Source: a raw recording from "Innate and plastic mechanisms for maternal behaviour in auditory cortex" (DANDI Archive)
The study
The authors image calcium in excitatory or inhibitory neurons of the auditory cortex of female mice while playing tones, recorded pup distress calls and tempo-morphed calls. They ask how much of the cortex's sensitivity to pup calls is innate and how experience with pups and oxytocin shape it.

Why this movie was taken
It is one of many recordings made in virgin females at baseline, at first pup retrieval and 24 h later; it was not chosen for what it shows and may be uneventful. This virgin was co-housed with a mother and litter and imaged in vivo 24 h after first retrieving pups. Prototypical calls (most common interval between syllables) and non-prototypical calls were played; the session label lists j1a (non-prototype), p26 and j8a (prototypes). Sound times are not stored, so brightening cannot be tied to a given call. One grey two-photon panel shows a calcium indicator (type not recorded) in inhibitory neurons, brighter as calcium rises with firing. The clip covers 59.14 s, about 0.26 s per frame, from raw frames 155-388 of 1220, with a 3-frame (0.8 s) running mean, slight smoothing and fixed contrast. No motion or bleaching correction; scale not recorded; orientation may be rotated or mirrored.

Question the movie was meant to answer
Do inhibitory neurons change their calcium signal while pup calls are played, which ones, and when?

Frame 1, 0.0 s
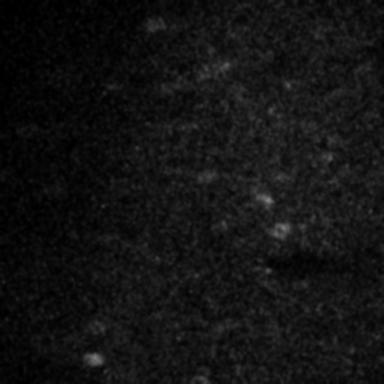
Inhibitory neurons of the auditory cortex sit here among unlabelled excitatory cells, whose firing they restrain and time. In cortex generally, sound drives excitatory cells and interneurons together, and GABA release then sharpens which sounds, and which tempos, get through. Spikes open voltage-gated calcium channels, so the indicator reports firing as a rise in somatic calcium that outlasts the spikes, typically by a fraction of a second to seconds. The experiment asks whether these cells respond to pup calls of typical or altered tempo in a virgin that began retrieving a day ago, when oxytocin-dependent plasticity may have changed inhibition.

At this moment only a sparse set of somata stands out, as expected if interneurons are a minority. One cell is a ring around a darker centre, fitting an indicator kept out of the nucleus; a close neighbour and a distant cell are similarly bright, while several others barely exceed the neuropil. The dark strip beside the ring-shaped cell is probably a blood vessel, which carries no indicator and absorbs light. Most of the population therefore looks quiet or weakly labelled. A single frame cannot separate high calcium from high expression or better focus, so the bright cells are not yet demonstrably active.

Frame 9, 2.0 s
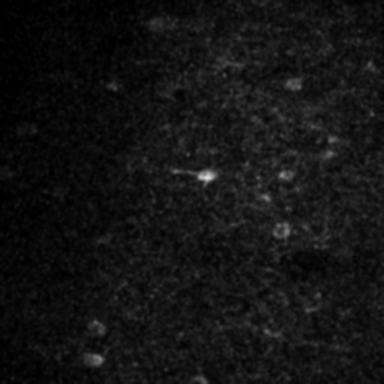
The imaged plane probably slid to a slightly different depth as the brain moved, so the sudden appearance of one brilliant interneuron cannot be read simply as firing. Its soma is barely above the neuropil until about 0.8 s, then climbs steadily from 1.0 s to become the brightest cell by 2.0 s, with a long process and a shorter one below it. That course would suit a burst of spikes letting calcium into soma and proximal dendrites, blurred by the running mean.

Over the same second, however, other somata emerge, while the cell near the ring-shaped neuron shrinks and the dark probable vessel fades. Firing cannot fade a vessel, but a depth shift can do all of this. The ring-shaped neuron persists with a clearer dark nucleus, supporting nuclear exclusion of the indicator. The brilliant cell may also be active, since it outshines every other soma; a later decay while its neighbours hold steady would support that.

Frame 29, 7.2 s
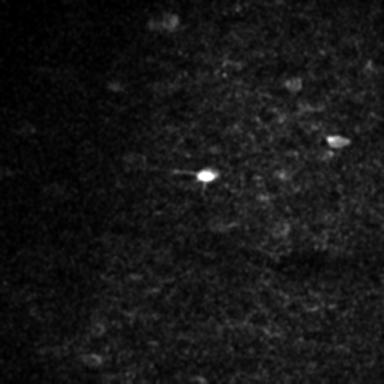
A second, spindle-shaped interneuron gives a fair hint of firing, because its signal climbs about threefold from 4.1 to 7.2 s with little change in shape while much of the fine neuropil texture around it persists. Calcium building up during repeated spikes would look like this, though a small depth change could contribute. The small cell beneath it does the reverse at first, fading to less than half between 4.1 and 5.9 s, then recovering by 7.2 s. Inhibition between the two, or a plane creeping from one to the other, could produce that exchange.

The brilliant cell reaches the display ceiling by about 2.5 s and stays there, so the decay I looked for does not appear. Sustained spiking could hold calcium high this long, but so could strong expression in a cell now well in focus, and clipping hides any fluctuation. In the distant pair, one soma brightens to a ring near 3.3 s and is back to its starting level by 5 s, while the other fades. The ring-shaped neuron by the vessel also dims and its ring blurs, which suggests the plane is leaving the level of its nucleus rather than that the cell is inhibited.

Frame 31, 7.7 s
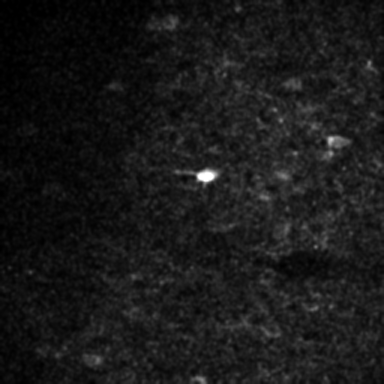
Neurites across the whole field probably take up calcium together. The neuropil signal rises by a third to a half within about a second, from 6.6 to 7.7 s, while the dark probable vessel gains far less, so stray light is an unlikely source. Neuropil here should be mainly dendrites and axons of labelled inhibitory cells, many with somata out of the plane, so this is the first sign of a shared population event. A sound could drive it, and so could movement or arousal, since motor feedback activates some auditory cortex interneurons (PMC10216262). Depth alone explains it poorly: the tissue hardly moves sideways, and the change of plane near 1-2 s altered the average neuropil by only about a tenth.

The somata do not follow as a group. The spindle-shaped cell loses nearly a third of its signal between 7.2 and 7.7 s, mostly in the body, while the small cell beneath it has more than doubled since 6.6 s, and the ring-shaped neuron does not rise. The brilliant cell's shorter process loses its far end and an upper soma breaks into stripes, so some movement accompanies the event and may contribute to these opposite changes. The brilliant soma remains clipped.

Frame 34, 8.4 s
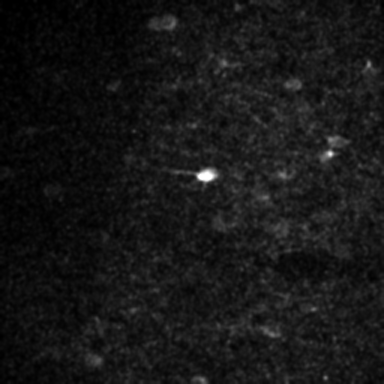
The shared neuropil signal falls back quickly, as calcium cleared from neurites after a brief common burst would: by 8.4 s it has lost nearly half of its rise. A lasting change of plane would not reverse like this.

Meanwhile two neighbouring interneurons change in opposite directions. The small cell beneath the spindle-shaped one continues to brighten, gaining about 70% from 7.7 to 8.4 s, most strongly at its end nearest that neighbour, while the spindle cell fades by about a third and holds its outline. Spiking in one cell as calcium is cleared from the other would look like this, and the spindle cell could even be inhibited by its neighbour, since some cortical interneurons target each other. Nothing here shows such a connection. A plane sliding from one cell into the other remains an alternative, although the fine neuropil texture around the pair changes less than it usually does over a few seconds.

The striped upper soma becomes round again, a pair of somata farther up regains clear outlines, and a faint soma emerges on the far side of the brilliant cell. The brilliant soma remains clipped, although its longer process can be followed farther.

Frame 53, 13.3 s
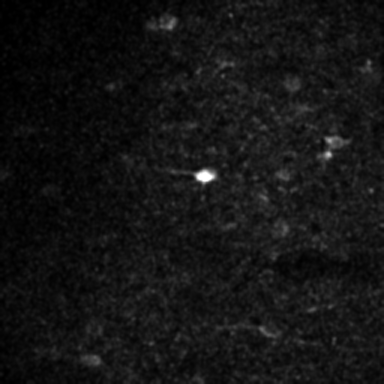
Three interneurons brighten together near 10-11 s, probably because they fire, since the fine neuropil texture around them barely changes between 9 and 13 s. A distant interneuron with a long process, near the field edge, rises about 2.5-fold from 10.0 to 10.7 s, holds for nearly a second and is almost back to its starting level by 13.3 s. A fast rise and slower fall at a steady level is what a calcium transient should look like. The spindle-shaped cell is dimmest near 9.7 s, more than doubles by 11.0 s and stays bright through 13.3 s, its rim standing out from a darker centre, probably the nucleus. The small cell beneath it dips by a third near 9.8 s and recovers fully by 10.7 s.

Shared input, perhaps a sound, could raise all three, and their agreement weakens my earlier suggestion that one inhibits the other. The neuropil adds only small rises near 9.5 and 11 s, far below that of 7.7 s, so this looks like a few cells rather than the whole population.

The brilliant soma remains clipped. Its clipped area grows until about 11 s and then shrinks, so it may have joined in, but its lasting brightness increasingly favours strong expression or high resting calcium.

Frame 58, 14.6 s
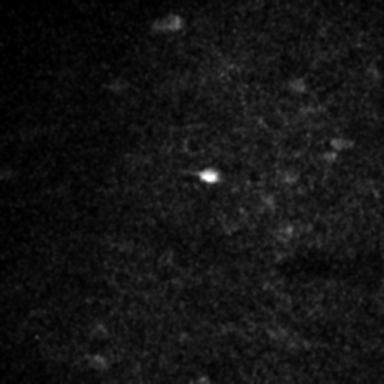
The imaged plane probably slides off several interneurons together, so their dimming is weak evidence that they stopped firing. The tissue shifts slightly sideways, and from about 13.8 s the spindle-shaped cell and the small cell beneath it fade in step. The distant interneuron loses its long process and then almost its whole soma, while the upper pair stays fairly bright but smears. A soma on the far side of the field strengthens briefly near 14.1 s, as if passing through focus.

The brilliant cell loses much of its clipped area. Its short process fades by 14.1 s, its long one shortens, and one side of the soma dims while the other stays clipped. Calcium clearance could dim thin processes first, because they have more membrane per volume, but lopsided somatic dimming during a shift better suits a changing optical section. The shift comes about three seconds after the spindle cell's rise near 10-11 s, so it says little about that rise.

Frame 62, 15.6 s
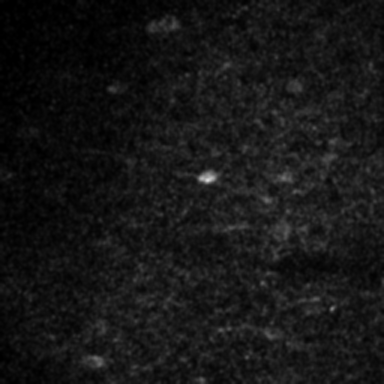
The imaged plane probably moves further out of the brilliant interneuron and into a layer of thin neurites, so this cell's fall below the display ceiling is still not clear evidence of less firing. Its soma dims steadily from 14.6 s and by 15.6 s is no longer clipped, with one margin brighter than the paler interior. That interior could be the edge of a nucleus that excludes the indicator. Calcium clearance after spiking could also take about a second, but the long process should then dim too, and instead it stays traceable while the soma fades.

Thin strands, probably dendrites or axons, emerge from about 15.1 s in separate parts of the neuropil and persist to 15.6 s. Over the same interval the spindle-shaped cell nearly disappears, the upper pair dims, and a distant soma sharpens. Calcium rising in neurites while somata quieten is possible, but one change of depth explains all of this more simply. The brilliant cell's calcium can now be followed if it stays in focus.

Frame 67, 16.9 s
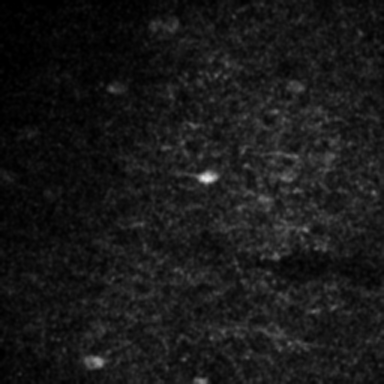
The neuropil brightens across the field to a peak near 16.9 s, about a third above its level at 14.6 s, which suits another shared rise of calcium in inhibitory neurites, although the plane has also just changed. Strands seen at 15.6 s fade or break up while a different one emerges on the far side of the brilliant cell, so sectioning clearly contributes. Rounded gaps stand out in the neuropil, some probably unlabelled excitatory somata; brighter neurites around cells without indicator would sharpen them, and so would better focus.

The brilliant interneuron partly regains its brightness within about a second, through renewed firing or because the plane cuts it at a better level. Soma and long process strengthen together from 16.1 s, peak near 16.4-16.6 s, then ease slightly. A short burst could raise calcium in both at once, but the soma's paler interior also fills in, as expected if the section moves off the nucleus.

A distant soma brightens by more than half and another also gains, whereas a soma nearby thins to a curved rim and the upper pair dims to outlines. The cells therefore do not share one course.

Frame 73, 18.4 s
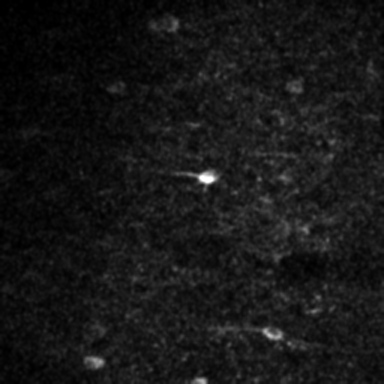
The interneuron with long opposed processes near the field edge gives one of the clearest calcium transients so far: its soma climbs almost fourfold from 16.9 to 18.4 s while the surrounding neuropil texture stays unusually constant. It builds from a faint outline to a bright rim around a dark, probably nuclear, centre, and it is the same cell that brightened near 10.7 s. Its processes were already traceable at 16.9 s, so at least some of the strands I treated as a separate neurite layer were probably its dendrites. They gain little while the soma rises, which suits calcium entering mainly at the soma during a burst of spikes. A soma cut by the very border of the field nearly doubles over the last second, so the two may share input.

The brilliant interneuron clips again by 18.2 s, while its long process strengthens and its short one returns, either from firing or from a small improvement in its focus. The neuropil is already fading from its 16.9 s peak, the strand beyond the brilliant cell fades, and the upper pair regains its outlines. Activity therefore seems confined to a few cells, with minor movement still mixed in.

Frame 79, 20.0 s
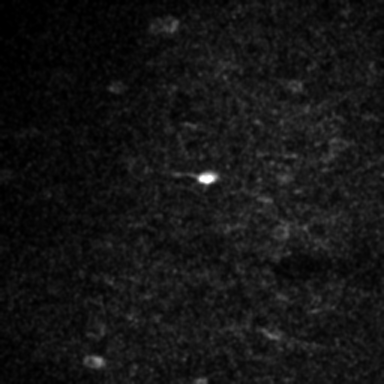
Calcium probably clears from the edge interneuron after its burst: the soma loses half of its rise by about 19.2 s and most of it by 20.0 s. A fall of this speed, slower than the last part of the rise, suits pumps and exchangers emptying the soma, and the neuropil around it at 20 s still resembles that at 16.9 s, when the cell was equally dim. The rim does fade unevenly, becoming a crescent by 18.7 s and then a short oblique streak, so slight movement probably contributes. The soma at the border of the field falls by half over the same 1.6 s, as expected if the two cells shared a drive.

The brilliant interneuron stays clipped while its two processes become fainter. That could be calcium falling in thin dendrites while the soma remains too bright to follow, or the processes leaving the plane. Beside the dark vessel a faint ring reappears by 20.0 s; it lies where the ring-shaped neuron stood at the start and is probably that cell coming back into focus. The upper pair and a distant soma remain bright, so there is no sign of a response across the whole population.

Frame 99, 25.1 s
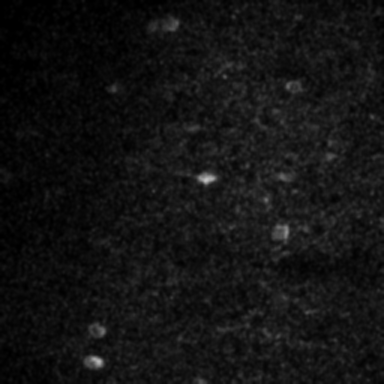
A distant interneuron now gives the longest likely calcium response: its soma rises about 2.5-fold from 20.7 to 22.7 s, stays high until about 24.0 s and has lost more than half of the gain by 25.1 s. Its outline stays nearly constant and the ring-shaped cell beside it does not brighten during the rise, so a burst of spikes lasting a second or two, followed by clearance, explains this better than depth. The neighbour does sharpen into a ring as the decline begins, so movement may hasten the fall.

The brilliant interneuron finally becomes readable. Its soma falls below the display ceiling after 20.0 s, dims by 21.8 s, rebounds at 22.5 s, dips again near 23.5 s and partly recovers by 25.1 s. Clearance and renewed spiking could work this fast, but the soma also changes outline and its long process nearly disappears, as a shifting section would cause. It does not follow the distant cell, so the two share no simple drive.

The ring-shaped neuron beside the vessel emerges clearly by 23.3 s and is a bright, partly filled soma by 25.1 s. More cytoplasm entering the plane explains this without firing, and the vessel also becomes less distinct.

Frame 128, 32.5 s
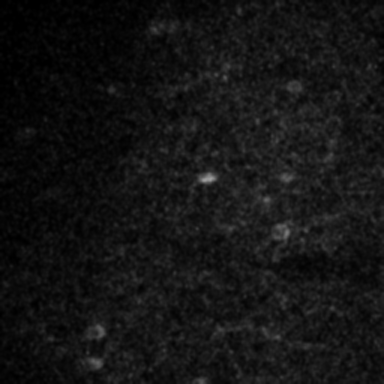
The brilliant interneuron dims and recovers once more, but its neighbour beside the vessel runs almost opposite, so a see-sawing depth probably drives both. The brilliant soma is weakest at 27.6 s, strongest at 30.0-31.2 s with both processes back, then falls by 32.5 s as the long process vanishes and a different faint strand appears beneath it. Calcium clearance could dim a process but would not exchange it for another. The vessel-side cell fades at 30.0-31.2 s and returns as a ring by 32.5 s. Inhibition between the two could also alternate them, but nothing shows a connection.

The distant interneuron completes the fall from its peak of 22.7-24.0 s: it is near its resting level by 26.4 s and stays low. Its ring-shaped neighbour meanwhile dims around 30.0-31.2 s and recovers without it, so the swings in depth that change the neighbour move this cell little. That strengthens calcium clearance after firing as the reason for its fall, although its flattened outline at 32.5 s means depth may still contribute.

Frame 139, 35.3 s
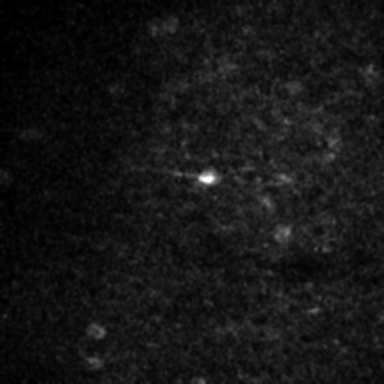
The brilliant interneuron climbs back to the display ceiling over about two seconds, and the plane probably re-enters its soma, although renewed firing may add to the rise. Its long process returns by 33.8 s and strengthens with the soma, as calcium spreading through soma and dendrite would look. Its short process appears by 33.5 s but is gone by 35.3 s, while the soma stays brightest. The soma also changes from a flat band to a taller, rounded body, and the strand network far beneath it fades by 34.3 s, all of which suits a moving section.

The vessel-side interneuron does not mirror this rise: its ring holds through 34.8 s, then loses contrast as its centre fills by 35.3 s. That weakens my claim that one see-sawing depth drives both cells, and leaves more room for real activity in the brilliant one.

The distant candidate soma stays low and thins further beside its persisting ring-shaped neighbour, giving no sign of renewed firing.

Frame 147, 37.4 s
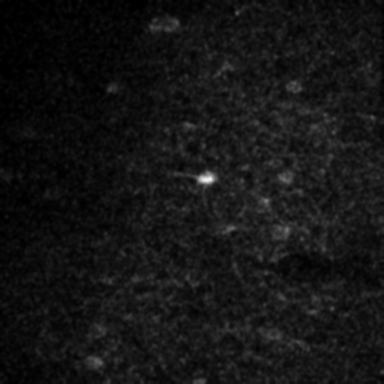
Neurites across the field brighten briefly, by about a fifth at 35.5-35.8 s, and a soma on the far side of the brilliant cell doubles with them and is back by 36.5 s. A short shared burst would do this, but the plane shifts at the same time and the event is over within a second, so I cannot separate the two.

The plane probably tilts or sinks through the brilliant interneuron, exposing a dendrite while the soma loses brightness. Its soma stays bright through 36.4 s, then falls mostly below the display ceiling by 37.4 s. The long process weakens near 36.4-36.6 s and returns, whereas the short one extends from a stub to a curved thread by 37.1 s. Growth would be too slow, and calcium clearance would not reveal a dendrite as the soma dims, so sectioning fits best. The vessel-side interneuron sharpens into a ring by 36.1 s and then fades, while fine strands emerge beyond the vessel.

In the distant pair the ring loses more than half of its signal by 37.4 s while its neighbour gains only slightly as its outline fills. Changing depth thus has a small effect on that neighbour, far below its 2.5-fold rise of 20.7-22.7 s, which still looks like firing.

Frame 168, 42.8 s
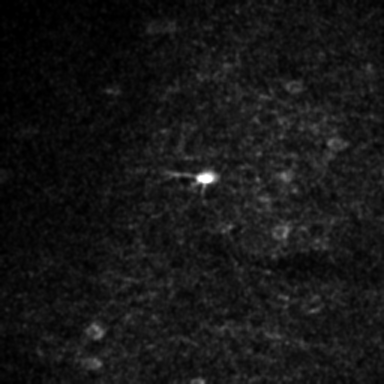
The plane probably returns to a level it held earlier, so the brilliant interneuron's climb back to the display ceiling again falls short of clear evidence of firing. Its soma is weakest at 38.4 s, rises by 39.9 s, eases slightly, then is bright and clipped by 42.8 s with the long process. The short process also strengthens and a third stub leaves the soma, fitting a multipolar interneuron. A burst could raise calcium in all these compartments together, and the neuropil gains some 15-20% between 40.4 and 42.0 s, so activity may contribute.

The vessel-side interneuron almost disappears at 39.9 s, then sharpens into a ring from 41.0 s. The distant ring-shaped cell more than doubles between 40.4 and 42.8 s, whereas the candidate soma beside it flattens but keeps about the same signal. This is no exchange of brightness: depth can change the ring strongly and leave its neighbour steady, so it does not account for the neighbour's large transient at 20.7-25.1 s. The ring's own rise could be firing or focus. The spindle-shaped cell starts to reappear near 42.7 s, the upper pair fades and an edge soma emerges, so no single course is shared.

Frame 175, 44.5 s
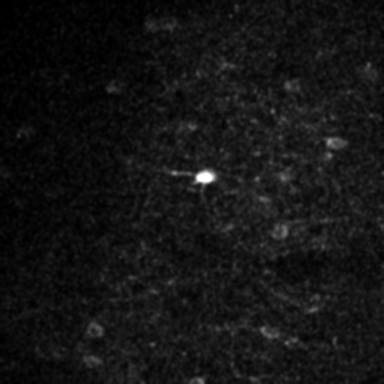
The plane probably slips again at about 43.5-44.0 s, and this time it exposes finer parts of the interneurons rather than a clear change in their firing. The brilliant soma stays clipped, so its calcium cannot be read. Its long process keeps a bright near segment, with a swelling at its far end by 44.5 s, while the short one lengthens into a curved thread and the third stub sharpens. Calcium entering dendrites could brighten them, but the distal long process fades meanwhile, so sectioning fits better.

The vessel-side interneuron peaks as a bright ring near 43.7 s and then loses a third of its signal, and by 44.3 s a thin strand runs away beside it, either its own dendrite or a passing neurite. Beyond the vessel, the edge interneuron with opposed processes re-emerges from about 44.0 s as a partial rim between its strands, at less than half of its 18.4 s peak. The spindle-shaped cell strengthens by about half over the interval. These cells brighten as the tissue shifts slightly and the neuropil turns darker and more speckled, so bursts remain possible but no shared response is evident.

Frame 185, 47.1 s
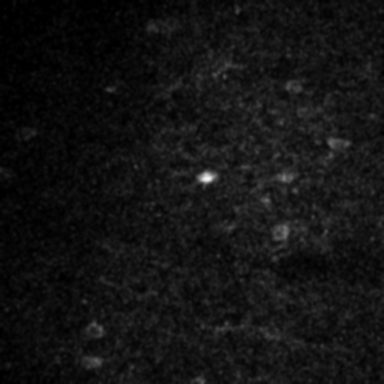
The brilliant interneuron loses signal from its processes before its soma, an order that calcium clearance after firing could produce, though a sinking plane remains likelier. The third stub is gone by about 45.8 s, the short process shrinks to a stub, and the long one fades gradually. The soma stays clipped through 46.6 s, then drops below the display ceiling by 47.1 s, leaving a bright lower margin and a paler upper part. That uneven soma suits sectioning, and clipping could have hidden an earlier somatic decline.

The vessel-side interneuron keeps its ring, so movement is not changing every cell equally and some real calcium fall is possible. Its neighbouring strand disappears, however, and the soma beyond the vessel loses its rim while a strand there persists. The distant pair also trades prominence again: the ring dims at 46.3-46.6 s as the candidate soma brightens, then returns. The spindle-shaped cell brightens near 45.8 s and fades by 47.1 s, too mixed with these changes to count as a response.

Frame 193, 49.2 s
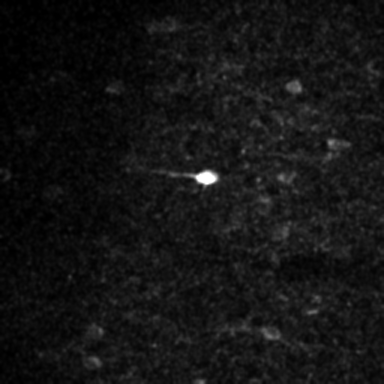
The brilliant interneuron climbs back to the display ceiling in about a second, perhaps with renewed firing, though the plane has almost certainly moved: the neuropil texture changes more sharply near 48.3 s than at nearly any other moment. Its soma is weakest near 47.3 s, rises from 48.0 s and is heavily clipped by 48.9 s. The long process reappears faintly at 48.1 s and strengthens with it, as calcium rising in soma and dendrite together would look.

An upper interneuron doubles from 48.0 to 48.8 s, as a filled soma rather than its former ring, and has just begun to ease by 49.2 s, while the tapered spindle cell also recovers. This is the nearest approach here to a shared rise among somata, but the neuropil does not surge with them, the vessel-side cell fades from its ring by 47.9 s and does not recover, and the distant ring-shaped cell blurs as its neighbour rounds up. Near the field edge, the soma with opposed processes re-emerges along a strand already visible at 47.1 s, supporting my view that such strands are its dendrites. Sectioning explains this mixture better than a common sound response.

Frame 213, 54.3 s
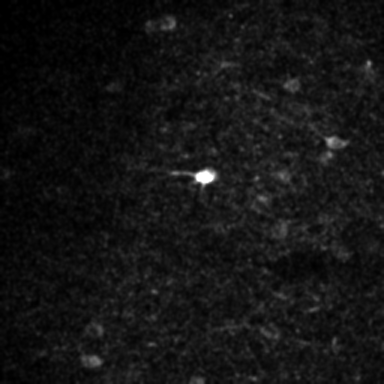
The distant interneuron probably fires a brief burst: its soma brightens by two thirds from 51.9 to 52.6 s and returns by 53.6 s with its outline unchanged, while the dim ring-shaped cell beside it hardly alters. This is smaller and shorter than its rise of 20.7-25.1 s but has the same character. Depth may add to it, since the texture around it is too faint to judge.

The edge interneuron with opposed processes also brightens, to a peak near 51.4 s, and then declines to a weak ring while its strand remains traceable, which fits calcium clearance. The spindle-shaped cell gains a little by 51.7 s, varies, then is clearly brighter by 54.3 s, when its tapering end also sharpens. The small cell beneath it emerges at the same time and a thin strand appears nearby, so shared input cannot be told from better focus.

The brilliant soma stays clipped throughout, hiding any fluctuation. Its short process becomes clearer and the near part of its long process strengthens, which calcium entry or sectioning could cause. The vessel-side interneuron is lost among strands by 50.9 s, returns as a ring by 53.5 s, then fades. The cells peak at different times, giving no sign of a population response.

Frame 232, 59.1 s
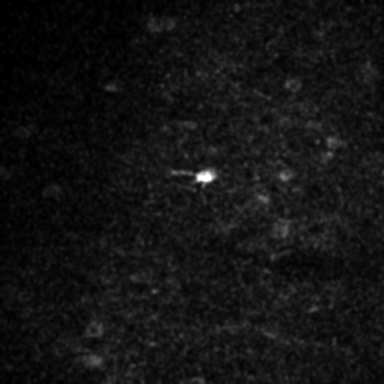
The spindle-shaped interneuron decays slowly: it peaks near 55.0 s with a bright rim around a probable nucleus, then fades over about four seconds to a weak outline by 59.1 s. Calcium cleared after firing could fall this way, and the small cell beneath it changes much less. The brilliant soma, distant candidate and upper pair also dim from about 55.8 s, however, so either a shared decline in activity or a slow depth shift is possible. Depth is likelier here, because the neuropil texture changes too. The vessel-side interneuron keeps its ring, a soma between it and the spindle cell sharpens, and by 59.1 s the brilliant soma partly recovers with its long process, now beaded, while a new strand appears beneath it.

Over the minute, the best evidence of activity lies elsewhere: the whole-field neuropil rise peaking at 7.7 s, the edge interneuron at 10.7 and 18.4 s, and the distant soma from 20.7 to 25.1 s. The brilliant and vessel-side cells mostly follow the depth of the plane. Without sound times none of these events can be assigned to a pup call, so the cells were active but their responsiveness stays unresolved.

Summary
Inhibitory neurons of the auditory cortex release GABA onto their neighbours. In cortex generally, this sharpens which sounds, and which tempos, drive excitatory cells. Their spikes admit calcium, which the indicator reports over a fraction of a second to seconds. Here a sparse set of interneurons comes and goes for a minute, through both firing and movement.

Neurites across the whole field brighten by a third to a half from 6.6 to 7.7 s and lose nearly half of this by 8.4 s, probably a shared calcium event. An interneuron with long opposed processes rises about 2.5-fold near 10.7 s and almost fourfold at 18.4 s, fading within two to three seconds each time. A distant soma rises about 2.5-fold from 20.7 to 22.7 s, is near rest by 26.4 s, and flashes again at 52.6 s. A spindle-shaped cell brightens near 5-7, 11-13 and 54-55 s.

One multipolar cell appears by 2.0 s and is clipped for about two thirds of the minute, with dips near 15.8, 21.7, 23.5, 27.8, 32.2, 38.3 and 47.3 s. Its dips, and the comings and goings of the vessel-side ring, mostly follow changes in the surrounding neuropil texture, so repeated movement in depth probably causes them.

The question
Partly answered. Some inhibitory neurons probably change their calcium: the edge cell (10.0-13.3 s and 16.9-20.0 s), because the neuropil texture around it stays steady while it rises and falls; the distant soma (20.7-26.4 s), because its outline holds and its neighbour does not follow its rise; and perhaps the spindle-shaped cell near 9.7-13 s. The neuropil rise at 7.7 s is a population event in neurites, without matching somata. The brilliant cell's rise (0.8-2.0 s) coincides with a change of plane, and clipping hides its later course. Sound times are missing, so no change can be tied to a pup call, or to prototype versus non-prototype. Spontaneous firing, movement and arousal remain possible drives, so the movie shows activity but neither a call response nor its absence.

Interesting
1. One interneuron far outshines the rest for most of the minute, with at least four times the typical signal of the next cell. It is also the brightest cell in another recording of the same field, which favours strong expression or high resting calcium over a single burst; tonic firing remains possible. I am confident it is an outlier but not of the cause. Unclipped imaging with a calcium-insensitive co-label, plus targeted recording, would separate these.

2. The neuropil rise at 7.7 s has few counterparts among the somata in the plane. It may come from axons and dendrites of cells elsewhere, driven by sound or by movement, which activates some auditory cortex interneurons (PMC10216262). Another recording of the same field shows similar brief rises. Confidence that it is neural is moderate. Sound and running records with a calcium-insensitive reference would tell.

3. Interneuron shapes differ: the brilliant cell shows three processes at 42.8 s, while the edge cell sends two from opposite ends (13.3-18.4 s). They may belong to different classes, such as basket and bipolar VIP cells, which could respond differently to calls. Confidence in class is low, since one plane misses dendrites. Z-stacks and post hoc staining for parvalbumin, somatostatin and VIP would test it.

